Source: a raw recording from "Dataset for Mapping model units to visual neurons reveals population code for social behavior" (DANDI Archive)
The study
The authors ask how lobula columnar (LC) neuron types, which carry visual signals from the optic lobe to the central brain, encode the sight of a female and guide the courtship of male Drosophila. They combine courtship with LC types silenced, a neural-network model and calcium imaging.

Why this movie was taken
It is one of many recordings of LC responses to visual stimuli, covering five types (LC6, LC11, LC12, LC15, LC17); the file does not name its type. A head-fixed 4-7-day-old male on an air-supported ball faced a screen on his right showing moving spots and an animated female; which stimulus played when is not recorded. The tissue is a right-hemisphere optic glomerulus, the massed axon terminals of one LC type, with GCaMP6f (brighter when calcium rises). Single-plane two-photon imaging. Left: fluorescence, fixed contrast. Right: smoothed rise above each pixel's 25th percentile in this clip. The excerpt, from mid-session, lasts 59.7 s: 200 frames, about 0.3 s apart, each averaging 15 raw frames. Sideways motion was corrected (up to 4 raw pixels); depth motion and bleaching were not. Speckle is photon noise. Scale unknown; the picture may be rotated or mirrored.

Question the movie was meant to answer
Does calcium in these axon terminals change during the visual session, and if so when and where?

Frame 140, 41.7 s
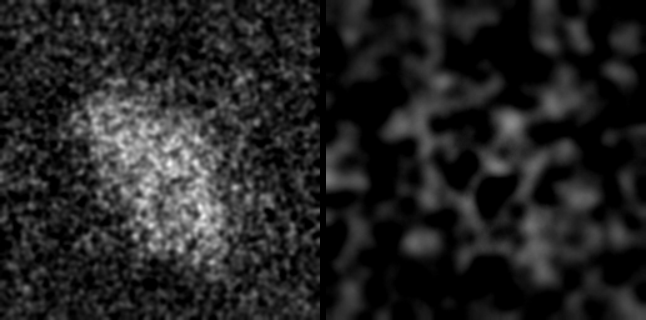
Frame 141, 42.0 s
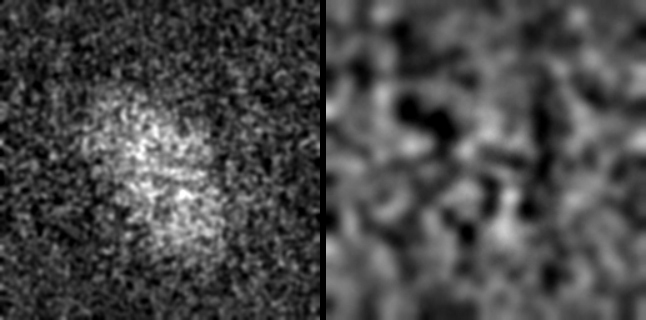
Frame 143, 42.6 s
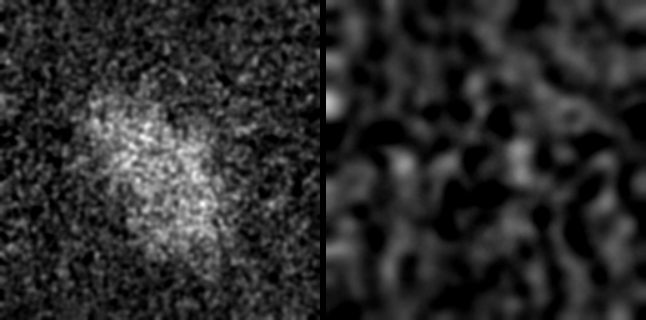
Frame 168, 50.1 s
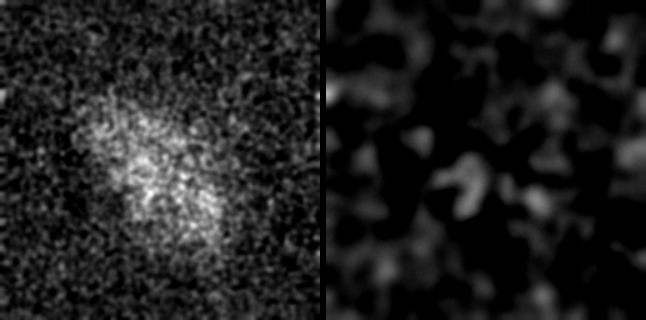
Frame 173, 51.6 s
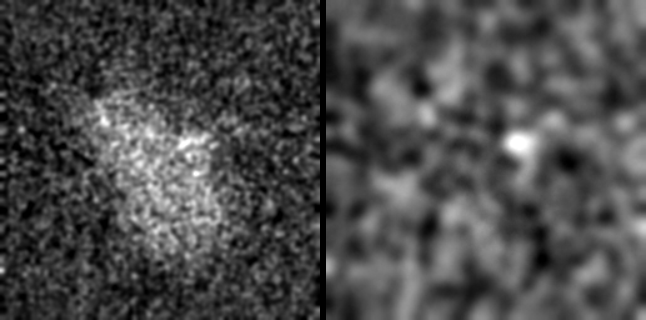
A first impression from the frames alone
Background collapses over about two seconds and returns within one frame while the glomerulus stays visible. Seen: unlabelled tissue dims from 45.9 s, is nearly black by 46.8 s and still at 47.7 s, and is back by 48.0 s. The glomerulus stays outlined and its grain becomes less noisy. Established: subtracting a constant offset leaves photon noise unchanged, whereas removing stray photons lowers it. Inference: most of the background is probably light leaking from the stimulus screen. The slow fall and abrupt return would then record a darkening scene that resets, such as an expanding dark object. That would be an unintended stimulus time mark in a file that lacks a stimulus log.

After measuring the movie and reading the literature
Light leak dims fly brain movies for two seconds
In this recording and four of five others, the background darkens for about two seconds and then recovers abruptly, most likely because light from the fly's stimulus screen leaks into the microscope and is briefly removed when a large black spot is shown.

What is untested comes first: without a stimulus log, photodiode trace or raw frames, I cannot show that the screen causes this event.

What is seen is clear. In frames 154-160 the background falls from about 7 raw units to the display floor, and by frame 161 it is back. The black look is partly clipping, so I used tissue that stays above the floor. It lost 26, 23 and 21 units in pixels averaging 28, 45 and 53. The loss is nearly the same whatever the brightness, so the glomerulus dims too.

The noise falls with it. In all three brightness bins it drops by a third to a half, close to what losing that many photons predicts. An electronic offset would not do this, and a weaker laser would dim bright tissue most. Stray light that is briefly removed fits best. Averaging and display processing cannot produce this pair of changes.

A fixed threshold finds similar dips in four of five other movies, five events in all. The fifth movie does not pass, and I withdraw it. The five complete dips, main included, last 7-8 frames. Noise falls as predicted in dim and middle tissue in four of the six dips. It is weak in one, and in other2 it rose, during a glomerular brightening that may mask the effect. Losses in the first dip of other6 were larger in bright tissue, 34 against 23 units, so a fall in glomerular signal may add to the offset there.

The terminals brighten during or at the end of three dips and not in the other three, including the main one. LC types differ in looming responses, but types are not named here, so this supports a visual event only weakly.

The source Methods describe black spots growing on a grey projected screen and a green detector. I put the screen at about 88%. A growing spot suits the graded dips, but the second other6 dip is abrupt. Disc models do not choose between linear growth and a stretched loom, and none fits the main dip closely.

Stimulus light entering two-photon detectors is known. PMC7515906 filtered it out in flies, and PMC7899518 describes it as a general additive background. The passages read in the source do not mention it. What is left is practical: deep dips may mark large dark spots, and the offset should be removed frame by frame. Background changes outside the dips showed no 10-s stimulus repeat, so a full stimulus log was not recovered. Whether published traces are affected is untested.

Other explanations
1. Electronic offset or subtraction step: predicts unchanged noise. Against: main noise fell by a third to a half, close to the photon prediction. About 1% for main; not excluded by noise for other2.
2. Laser, shutter or detector gain: predicts loss proportional to brightness. Against: near-equal loss, and fitted gain 1.17 and 1.00 at f159-160. But gain is noisy (baseline sd 0.21; 0.77 at f154), and the first other6 event lost more in bright pixels. About 2%.
3. Depth motion: against, uniform loss in the corners (f155: -8.9, -10.7, -8.6) and an unchanged outline. About 1%.
4. Fall in neural calcium: against, unlabelled tissue falls too. It may add to the first other6 event. About 1% as main cause.
5. Another lamp in the rig: additive as well, so no pixel test excludes it. Against: near-fixed length, graded onset and recurrence in several males. About 7%.
6. Screen blanking or a full-field dark step rather than a growing spot: fits the abrupt second other6 event; the graded falls of main and the first other6 event argue against it there.
7. Which spot: linear 20 deg/s (RMSE 0.104 main, 0.069 other6 first) and an 80-180 deg loom stretched to 2 s (0.118, 0.073) nearly tie, with screen size and onset fitted freely. Looms as printed fit worse (0.33, 0.31). No model fits main closely.

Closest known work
Nearest: PMC7515906 (opened, a check, passages): Drosophila two-photon imaging with a projector, with filters added to reject stimulus bleed-through. Same organism and problem; it prevents the leak. 
PMC7899518 (opened): stray stimulation light as an additive, clipping background in multiphoton imaging, and how to remove it. Same kind of artefact; tested on beads with a chopped laser.
PMC11136655 (opened): source; stimuli fit, leak not mentioned in the passages read.
PMC5293491 (opened, a check, passages): filtered LED display and LC imaging; does not address this event in the passages seen.
PMC7744102 (not opened; abstract): LC6 looming responses.
Left as new: only that this dataset shows such dips, and that they might serve as time marks.

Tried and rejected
Depth from background alone: hits the display floor.
other4 as a repeat: fails the fixed threshold, and its dim-bin noise did not fall (56 v 55). Withdrawn.
First-version claim that all dips bring terminal brightening or a shared cause by noise: narrowed to 3 of 6 and 4 of 6 dips.
10-s fictive-female repeats in the background: none in 6 movies (main -0.03).
Main background fluctuates field-wide outside the dip (left/right r 0.95, slopes 0.99-1.11 across brightness bins); cause not identified, and it counts against reading every background change as a stimulus.
Single-frame gain-and-offset fits: too noisy. First noise measure (residual variance) at f157 was 169 v 161 predicted and above f156's 138, so the fall was not smooth.
Exact stimulus from disc fits: ambiguous.
PROCESSING: clipping at the floor exaggerates the blackness but cannot produce the loss in unclipped pixels. Averaging 15 raw frames hides timing finer than 0.3 s, so 'within one frame' means within 0.3 s; in other2, other3 and other6 a partly recovered frame is seen. The fixed background subtraction and rigid shifts cannot lower noise with the mean this way. Short excerpts prevent a rate per session.

